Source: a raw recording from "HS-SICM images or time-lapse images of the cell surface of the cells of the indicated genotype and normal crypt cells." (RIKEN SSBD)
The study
The authors use high-speed scanning ion conductance microscopy to map the surface of live organoid-derived cells: mouse normal intestinal crypt cells, mouse intestinal tumour cells with combinations of driver mutations, and human colon cancer lines with or without TGF-β. There is one recording per condition.

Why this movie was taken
It is the recording for the AKTP genotype (ApcΔ716 KrasG12D Tgfbr2-/- Trp53R270H), one of a set made across genotypes and normal cells. No stimulus is recorded. A glass nanopipette maps height point by point, without contact or labels. Single top-down view, inferred to be the apical surface; colour is relative height, dark brown low through gold to white high (usual convention, no colour bar). Pixel size is unknown; the field is inferred to be some micrometres wide, interpolated from about 50 x 50 scan points. 22 frames, listed as 22.1 s apart, 0 to 464 s; no printed clock. Each frame appears levelled, so overall rise or fall is not shown. Frames are not aligned, so a shift of the whole pattern may be movement or drift. Straight vertical streaks or steps and single-point specks are probably artefacts.
Question the movie was meant to answer (inferred): what is the surface relief of AKTP cells, and does it change over several minutes?

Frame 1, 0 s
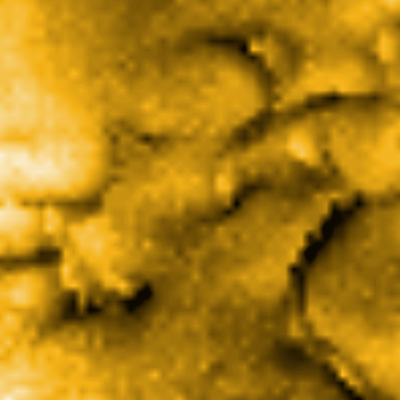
These are intestinal tumour cells carrying four drivers: Apc truncation activates Wnt/β-catenin signalling, KrasG12D sustains growth signalling, Tgfbr2 loss removes TGF-β restraint, and Trp53R270H is a mutant p53. In normal intestinal epithelium, the apical membrane rests on cortical actin and myosin, ezrin ties it to actin-bundled microvilli, and junctions seal each cell to its neighbours. In other cells Ras acts through Rac to drive actin ruffling (PMC11507850), and Trp53R270H makes Apc-mutant mouse intestinal tumours more invasive (PMC5658682), though its effect on the apical cortex is not established here. The recording therefore asks what relief the AKTP surface adopts and whether the unstimulated cortex remodels it over minutes.

At the start the surface is uneven and divided into smooth, rounded lobes by narrow, curved clefts, rather than carpeted by uniform microvilli, although single microvilli could escape such coarse sampling. The lobes may be separate cell tops meeting at junctions or, in a field only micrometres wide, folds and bulges of one or a few cells; height alone cannot decide. The tallest lobe stands beside a lower sheet whose margin ends in short, finger-like points above a deep hollow. That margin is probably an actin-supported ruffle or protrusion, though its vertical tips may be exaggerated by scanning. One frame cannot show whether it is advancing, retracting or stable.

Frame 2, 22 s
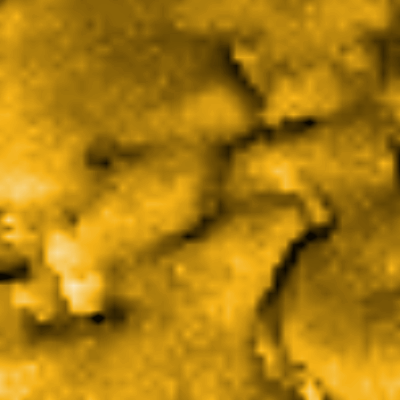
The cortex is remodelling unevenly within a single 22 s interval. Much of the relief, including the deep cleft around the large smooth lobe, moves together in one direction, so that displacement is cell movement or stage drift and says little about the cortex. Other changes do not fit a common shift. The rounded lobe loses much of its dome and its curved border straightens, while a new furrow links two clefts that were separate, cutting across the sheet between them. A nearby bump lengthens into a narrow ridge reaching the large cleft, and the finger-tipped margin becomes a taller, blunter knob.

Such speed suits actin assembly and myosin-driven tension reshaping membrane folds; cell division or growth would be far slower. A furrow opening this fast favours folds or overlapping edges over fixed cell boundaries, at least there. The margin is probably a ruffle folding upward, but one interval cannot show whether these changes persist.

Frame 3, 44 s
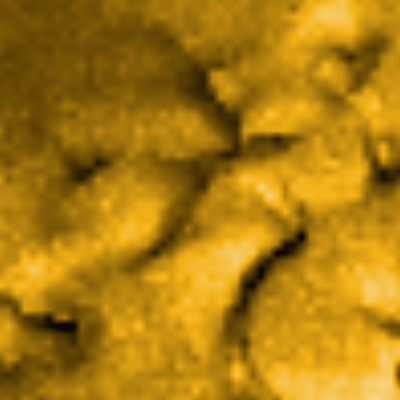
The AKTP cortex keeps remodelling its small folds while holding its main clefts. The whole relief again shifts together, so I discount that motion. Beyond it, the tall knob beside the hollow has largely subsided, leaving a low, sharp margin. A ruffle that rises and sinks within about 40 s fits actin assembly followed by disassembly or folding back, although the knob could also have tilted out of reach of a top-down scan.

The shallow side furrow running toward the large cleft has mostly filled, and the end of the narrow ridge there has lost its distinct tip. The dome near the cleft junction flattens further. In contrast, the deep curved cleft keeps its course, and the furrow descending from the cleft junction now forms a continuous diagonal groove. These persistent grooves are the better candidates for cell borders or overlapping edges, while the filled furrow was probably a transient membrane fold. Brighter patches elsewhere may partly reflect frame levelling.

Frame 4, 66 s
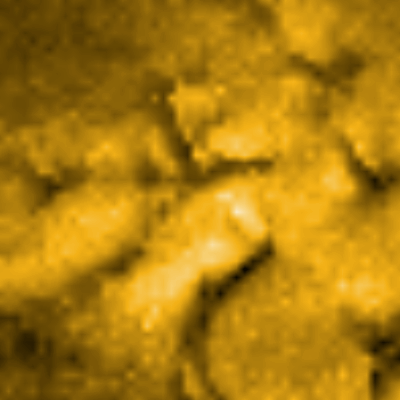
The cortex is closing one groove and raising the membrane beside it. After discounting the continuing common shift, the diagonal groove below the cleft junction has lost its continuity: its upper half has filled to a shallow trough with a small pit, while its lower end remains. This weakens my earlier suggestion that it marks a cell border; it now looks more like a fold, or a gap being covered by a moving sheet edge.

The sheet between that groove and the deep cleft has risen into a more continuous ridge, and the short ridge at the cleft's tip has thickened. Local actin assembly or myosin-driven bunching of the cortex could do both, though levelling may exaggerate the height. The deep cleft persists, but its curve now has a sharper bend, so its lip is deforming while the separation holds. It remains the better candidate for a cell border or overlapping edge. The low margin beside the hollow has lost its sharp edge, consistent with continued ruffle collapse.

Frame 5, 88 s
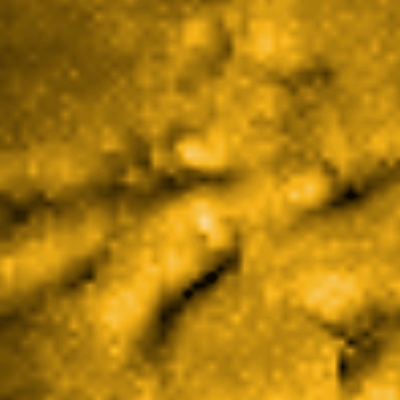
The AKTP cortex is redistributing its relief, closing some clefts while deepening and joining others. After discounting the common shift, the steep branch that descended into the cleft junction has largely filled and the raised lobe beside it has flattened. Meanwhile the shallow link running from the junction to a neighbouring pit has deepened into a nearly continuous furrow.

The deep cleft by the smooth lobe is now straighter and darker along its upper part, but its lower limb has become shallow. The sharper bend of the last note was therefore temporary, and the cleft's full curved course is less stable than I thought; only the upper segment still stands out as a possible cell border or overlapping edge. The ridge alongside has lost some height, suggesting that the earlier bunching is relaxing, although levelling may contribute. Coordinated tension in the actomyosin cortex could probably pull one fold straight while letting others flatten, but sliding of overlapping cell edges would look similar.

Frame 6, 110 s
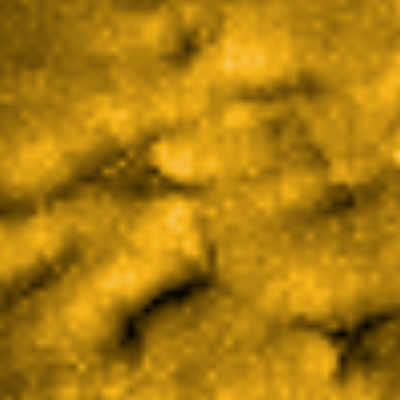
The AKTP surface is sliding and bending unevenly, so its motion is not all stage drift. The deep cleft and its ridge travel further than the pit and hollow on the opposite side of the smooth lobe. Sheets or cell edges are therefore probably moving relative to one another, though drift during a scan could also stretch the pattern.

The deep cleft has bowed again around the smooth lobe and its lower limb has deepened, reversing the straightening and shallowing of the last interval. I was too quick to doubt its full course: the separation persists while its lips flex, which supports a cell border or overlapping edge without proving it. Fluctuating actomyosin tension could probably cause this.

Elsewhere, the groove beyond the ridge has lengthened, the furrow at the cleft junction has forked around a small patch, and the pit has become shallower. The hollow now forms a clear three-armed cleft, which could be a meeting of three cell edges or simply of folds.

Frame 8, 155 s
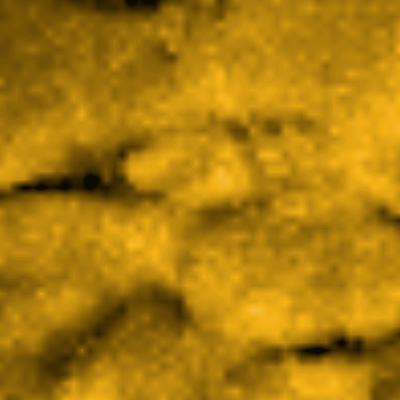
The AKTP cortex is trading relief between clefts, which narrow and deepen in some places while broadening and filling in others. After discounting the shared shift, the deep cleft around the smooth lobe fills stepwise: its upper part shallows first while the lower limb stays deep, then the whole arc becomes a broad trough. The groove beyond the neighbouring ridge nearly fills too, and that ridge flattens into the sheet. Meanwhile, the broad cleft on the ridge's far side, next to a small rounded lobe, sharpens into a deep, straight slit.

Frame levelling alone could not produce these opposite changes. Actomyosin tension probably draws membrane into one fold as others relax, though sliding cell edges could do the same. The hollow's three arms also become essentially one slit, weakening my suggestion that three cell edges meet there. The smooth-lobe cleft keeps its arched course, so it may still be a border, but depth is clearly a poor guide to which clefts are borders.

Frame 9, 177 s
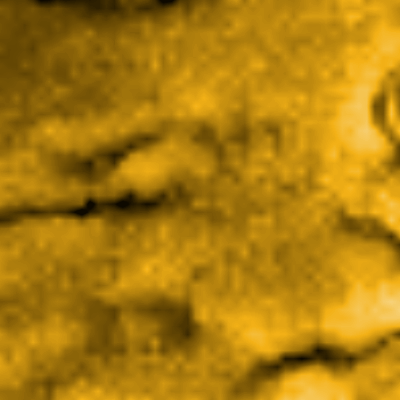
The AKTP cortex is reorganising one broad cleft into two while the smooth-lobe trough breaks apart. Beside the small rounded lobe, the wedge-shaped depression divides: membrane rises between a longer, thinner slit and a separate groove arching over the lobe. This is probably a fold or sheet edge pushed up into the cleft by actin assembly, though the lobe may have slid forward.

The smooth-lobe trough loses most of its sloping limb, leaving a shallow patch and a deeper corner. Its arched course therefore no longer persists, weakening my case for a cell border there. Meanwhile, the slit at the former hollow lengthens into a cleft curving over a rounded lobe.

Structures on the far side slide toward the small lobe while the trough's corner does not, consistent with relative movement of sheets, although drift within a scan could mimic it. The curved groove newly visible at that margin was probably carried into view rather than formed now.

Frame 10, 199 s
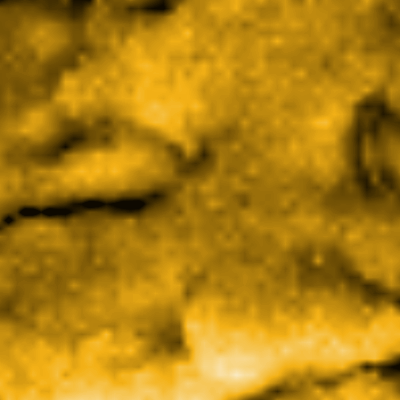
The AKTP cortex is sharpening the clefts around one raised flap while neighbouring membrane moves past it. Beside the small lobe, the slit deepens along its length, and the arched groove gains a distinct hook around the lobe's end. Between them, the lobe spreads into a long, low tongue, now nearly outlined. This is probably a membrane fold or overlapping sheet edge shaped by actin and cortical tension; a separate cell tip remains possible.

The far-side grooves shift by about a tenth of the field width and the cleft at the former hollow by roughly half as much. The slit's inner end moves least and the slit hardly moves sideways, although sliding along its own length would be hard to see. That gradient fits shearing between sheets, but drift during a scan could produce it too. The curved groove at the far margin now frames a narrow ridge, mostly because more of it has come into view.

The smooth-lobe trough keeps shrinking towards its deep corner, whose straight edge may be a scan step. The ridge beside the former hollow stands higher, possibly through cortical bunching, although levelling could contribute.

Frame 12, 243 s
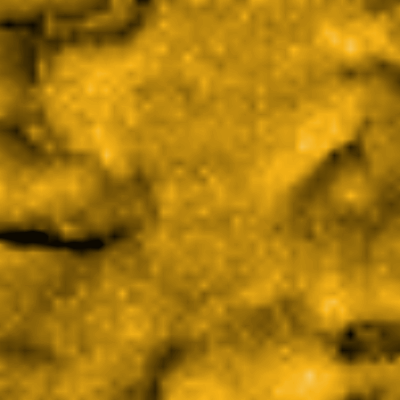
The AKTP cortex is broadening narrow grooves into hollows as neighbouring membrane bulges. At the far margin, the tight groove around the narrow ridge opens into an arch, then a wide, sloping depression with a rounded bump inside, while the adjoining sheet rises along its edge. Actin-driven bulging with uneven actomyosin tension could probably reshape a fold this way, though a sheet edge pulling back would look similar.

The diagonal groove nearby fills along most of its length, while its outer end deepens into a hollow. Beside the small lobe, the tongue's tip sinks and its hook spreads into a shallow basin, but the slit stays deep.

That slit first moves along its length, then sideways with the rest, so steady shearing is less likely than I suggested. The smooth-lobe trough's deep corner also becomes a slanted, curved groove, so its straight edge was not merely a scan step. Grooves at the opposite margin were probably carried into view.

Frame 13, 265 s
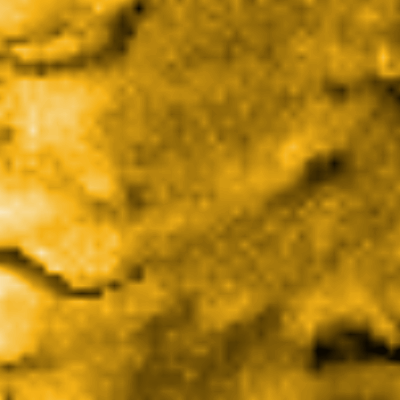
The AKTP cortex is raising membrane on both sides of the slit beside the small lobe, bending and narrowing the cleft between them. The formerly straight slit becomes a thin, sagging curve: its inner end moves much further than its outer end, so a common shift cannot explain the bend. Across it, a smooth dome appears where the sheet was nearly flat. Actin assembly or pressure against a locally weakened cortex could probably drive such bulging, although levelling may exaggerate the height on this side.

The tongue swells and merges with the neighbouring sheet as the arched groove between them fills, leaving mainly a small pit from the hooked basin. This weakens my suggestion of a separate cell tip; the tongue was more likely a fold. The slit persists, so it could still be an overlapping edge or border.

On the far side, the wide depression contracts to a compact pit and its inner bump levels into the sheet, while the hollow beyond it deepens. That broadening was therefore brief.

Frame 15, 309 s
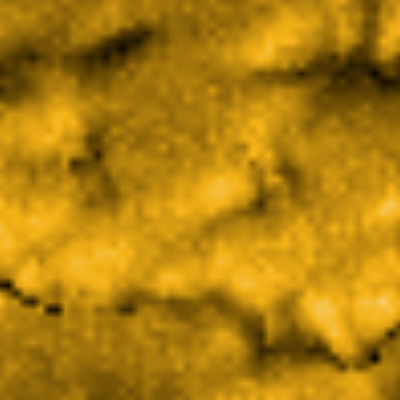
The AKTP cortex is pushing membrane across the deep hollow while linking scattered depressions into one long boundary. Beyond the common shift, a pointed tongue extends from the hollow's lip almost to its far side within about 22 s, then rises, leaving a thin cleft around its tip. Such a fast, narrow advance fits actin-driven protrusion of a ruffle or sheet edge, although a rigid fold could also have tilted over.

Between the hollow and the slit beside the small lobe, broad shallow depressions become a narrower curved groove beneath a raised, lobed margin. The slit breaks into pits as its lips draw together, yet it now lies nearly in line with this groove. That strengthens the case for one overlapping sheet edge or cell border, without settling which. The dome across the slit was probably largely carried out of view.

The compact pit divides around a small ridge, so its contraction was also temporary. A neighbouring groove lengthens and deepens.

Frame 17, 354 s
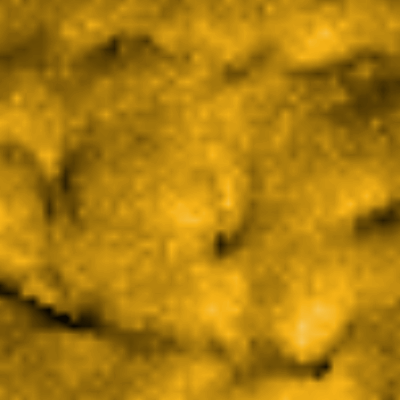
The AKTP cortex is reopening one boundary while pushing membrane into the hollow at its other end. The slit beside the small lobe first rejoins from pits into a deep line by 331 s, then straightens into a diagonal cleft continuing through a shallow groove to the hollow. Its breakup was therefore brief, or the coarse scan missed parts of a very narrow gap. This continuity favours an overlapping sheet edge or cell border, though a long fold remains possible.

The tongue in the hollow broadens into a rounded lobe as the cleft along its outer flank shallows and the hollow narrows. This is probably a protrusion spreading by actin assembly, or a fold settling.

Two other grooved sites form pointed ridges. One, in the divided pit beside the central dome, becomes outlined by a hooked groove with a deep pit at its tip. The other, near where the hooked basin lay, points into a V-shaped groove that then splits around it. Similar actin-driven folding could produce both. The cleft at the margin nearer the tongue was probably carried into view.

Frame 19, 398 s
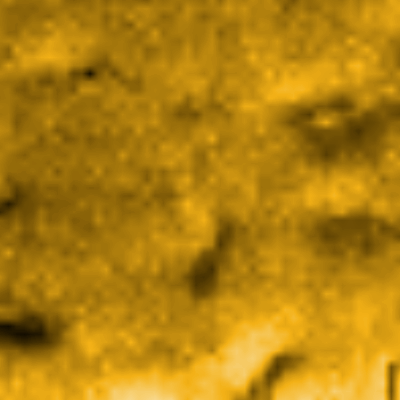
The AKTP cortex is closing the middle of the boundary I had traced between the slit and the hollow. The shallow groove linking them breaks up by 376 s and is nearly level with raised membrane by 398 s, while the slit's inner end first opens into a deep, blunt pit and then narrows somewhat. The long line was therefore probably a chain of folds, or a sheet edge that closes down in places, and my case for one continuous cell border is weaker.

At the hollow, the rounded lobe becomes a long, tall ridge beside a diagonal groove, possibly through actin-supported folding, although levelling may exaggerate its height.

The pointed ridge beside the central dome first merges into a broader swelling as its hooked groove lengthens diagonally. The swelling then sinks as the groove widens into a shallower oval basin, consistent with a brief bulge relaxing. The other pointed ridge, in the V-shaped groove, also flattens by 376 s as it nears the edge of view, so both were short-lived. The broad depression across the field keeps a small bump inside while drifting with the surface.

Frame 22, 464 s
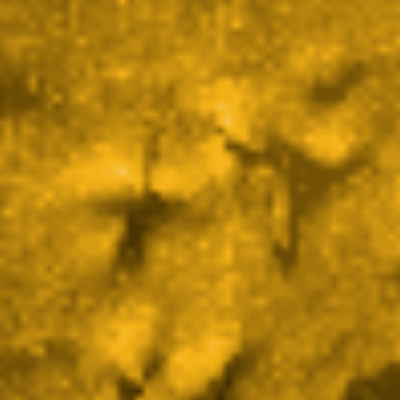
The AKTP cortex is still remodelling as the recording ends, opening branched clefts while membrane bulges around them. The oval basin beside the central dome first spreads and grows a shallow groove toward the broad depression across the field. By 464 s that link has closed, while the basin gains a cross-arm beneath two raised lobes. Meanwhile the broad depression loses its inner bump, narrows into a slanted groove, then reopens as a branched hollow. The two sites move in different directions in two of the three intervals, so a steady common drift cannot explain this, though drift that changes within a scan might contribute. Local actin assembly and uneven actomyosin tension could probably do so, and sliding sheet edges remain possible. Straight vertical elements in the last frame may be scan artefacts.

The tall ridge where the tongue crossed its hollow sinks, and a second lobe rises beside it. A separate slit near the opposite margin deepens, then shallows as it drifts toward the edge.

Over nearly eight minutes, no cleft has proved to be a fixed border. The surface has also slid by about a whole field width, so no cleft stayed in view throughout; what is seen is best read as continual refolding.

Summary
The AKTP tumour-cell surface behaves as a mobile cortex of lobes, flaps and clefts that refold within tens of seconds. Actin assembly probably raises flaps while uneven actomyosin tension draws clefts in, but neither protein was imaged. At 0 s, smooth lobes stand between deep clefts, and a finger-tipped margin overhangs a hollow. That margin becomes a blunt knob at 22 s and subsides by 44 s. The cleft around the smooth lobe straightens at 88 s, bows again at 110 s, fills to a trough by 155 s and breaks up at 177 s. Meanwhile, a slit sharpens beside a small lobe (155–199 s), bends by 265 s, breaks into pits at 309 s and rejoins by 331 s. A tongue crosses another hollow by 309 s and broadens by 354 s. By 464 s, branched hollows lie between low lobes. The pattern also travels throughout, by about one whole field width in total, so the last frames show almost entirely different membrane from the first.

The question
The movie answers partly. It shows the form of the relief clearly: rounded lobes, ridges and flaps separated by curved clefts, with no visible carpet of microvilli at this sampling (0, 88 and 177 s). It also shows that the relief changes over minutes. The knob's rise and fall (0–44 s), the smooth-lobe cleft's breakup (88–177 s) and the tongue's advance (by 309 s) cannot be explained by a uniform shift. It does not give absolute heights, sizes or net rise, because scale is unknown and frames appear levelled. Drift limits tracking, and cell borders remain unidentified. One recording cannot link this behaviour to the four mutations. In the study's normal crypt recording, relief is about as strong and travels about as far; after local shifts are allowed for, both surfaces change by about a third of their relief per frame. The Apc-only recording is much flatter. Rapid refolding is therefore not special to AKTP.

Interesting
1. Clefts close and reopen: the slit fragments at 309 s and rejoins by 331 s. This could mean flexible folds or overlapping cell edges rather than sealed, fixed junctions. I am fairly sure of the changes, though coarse scanning can miss narrow gaps; I am unsure of their identity. Finer scans combined with labelled E-cadherin, ZO-1 and membrane would tell.

2. Flaps advance and collapse quickly: the knob lasts under about a minute, and the tongue crosses its hollow in roughly 22 s. They may be actin-driven ruffles. Ras can drive ruffling in other cells (PMC11507850), but normal crypt cells without mutant KRAS refold at a similar rate, so KRAS need not be the cause. I am moderately confident of ruffling; a KRAS contribution is only a guess. Actin imaging, with Arp2/3, Rac or KRAS-G12D inhibition, would test both.

3. Neighbouring surface regions move unequally (110 s; 398–464 s), perhaps because cells or sheets slide past one another. Confidence is low to moderate, since drift within a scan can mimic this. Substrate-fixed markers, reversed scan direction and tracked membrane beads would separate the two.

